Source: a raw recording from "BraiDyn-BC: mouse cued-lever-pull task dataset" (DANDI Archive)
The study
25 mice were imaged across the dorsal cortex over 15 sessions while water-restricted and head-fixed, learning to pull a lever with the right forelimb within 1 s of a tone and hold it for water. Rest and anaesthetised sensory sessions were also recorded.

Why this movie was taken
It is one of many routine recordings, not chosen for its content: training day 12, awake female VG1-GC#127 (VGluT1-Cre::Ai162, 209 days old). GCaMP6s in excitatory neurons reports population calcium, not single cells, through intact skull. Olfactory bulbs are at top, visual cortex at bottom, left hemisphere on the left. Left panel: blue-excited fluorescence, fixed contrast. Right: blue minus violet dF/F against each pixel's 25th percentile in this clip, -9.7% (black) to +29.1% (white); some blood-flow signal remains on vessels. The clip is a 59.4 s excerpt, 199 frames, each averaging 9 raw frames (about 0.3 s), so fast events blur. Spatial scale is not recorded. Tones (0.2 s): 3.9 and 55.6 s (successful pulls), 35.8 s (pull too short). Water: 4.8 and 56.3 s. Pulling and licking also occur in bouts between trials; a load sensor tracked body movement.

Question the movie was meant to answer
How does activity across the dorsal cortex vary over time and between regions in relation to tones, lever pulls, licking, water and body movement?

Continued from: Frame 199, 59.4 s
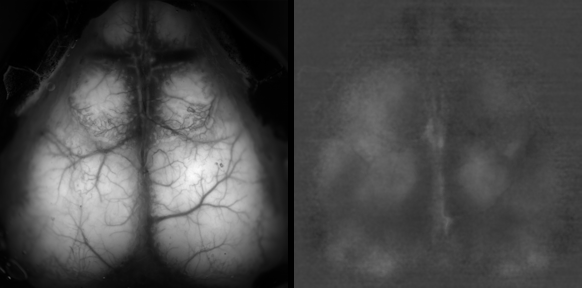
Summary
Excitatory neurons of the dorsal cortex work as linked groups of areas, usually paired across hemispheres, that take turns being active; GCaMP6s reports their summed calcium. One group, limb and mouth somatosensory cortex, follows movement: it rises within about 0.5 s of most bouts of licking and pulling, cued or not, and sinks into deep bilateral troughs, mostly in the pauses between them (near 3.6, 13.5, 21.3, 33.3, 36.3, 39.9 and 55.5 s). A second group joins whisker and medial frontal cortex, often with probable retrosplenial cortex; it fired near 21.6, 24.6, 31.8, 35.7, 38.7-39.0 and 54.9 s, with or without licks and pulls, and often while limb cortex was low. Both rewarded trials brought broad excitation, from about 5 s and from 56.4 s, then a limb-weighted phase that faded within about 3 s although licking and pulling went on. The failed trial had a shorter frontal and limb rise at 36.9-37.5 s. Visual cortex had its own long active period from 44 to 54 s, the time of most body movement, and the olfactory bulbs varied partly independently. The clip ended with weak limb and visual activity. Area names are inferred from position.

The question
The movie answers this for movement better than for tones or reward. Limb cortex averaged about 7% while the mouse licked or pulled and 0.5% otherwise, and 25 of 33 deep-trough frames (below -3%) fell outside such bouts, which filled all but 37% of the time. Over 2 s periods, limb cortex and the bulbs followed body movement closely (correlation about 0.75), visual cortex less closely (0.5-0.7), and whisker and medial frontal cortex hardly at all. Limb cortex in the same mouse on day 4 also tracked body movement (0.76-0.82). Broad rises around water (5.1, 56.7 s) were no larger than the rise in an uncued bout at 14-15 s, so they do not show a reward signal by themselves. Tone responses remain unresolved: medial frontal activity strengthened at 3.9-4.5 s, before the first lick, but at 56.1 s it rose only as licking and pulling began. No consistent left forelimb response marked the pulls. Separating tone, pull, lick and water needs many trials, because they overlap within a second.

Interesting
1. Whisker and medial frontal cortex repeatedly rose and fell together, including in pauses with no licks or pulls (21.6, 38.7, 54.9 s). Whisking or an arousal change could drive this; whisker sensory cortex is known to project strongly to frontal whisker motor cortex (PMC5798595). I am fairly sure of the pattern, not the cause. Aligning it to face video and pupil size, then silencing one area, would test shared drive.

2. Somatosensory troughs came mainly in pauses between movement bouts, and several began as a whisker burst ended (32.1-32.7, 39.0-39.6, 54.9-55.5 s). The fluorescence fell about equally before blood-flow correction, so they are probably neural: lost movement drive, perhaps with inhibition. Others report mouth cortex dipping after a whisker stimulus in mice withholding licks (PMC8285666). Electrical recordings of spiking during such pauses would test this.

3. The olfactory bulbs sometimes rose as cortex quieted (27.9, 32.7 s) and sometimes fell alongside it (39.3 s). They tended to be lowest around the start of licking bouts and highest about a second after the end. Changed breathing during licking could explain this. I am moderately sure of the variable coupling and unsure of its source, since VGluT1 fibres from cortex could also contribute. Measuring breathing, with nostril block, would test this.

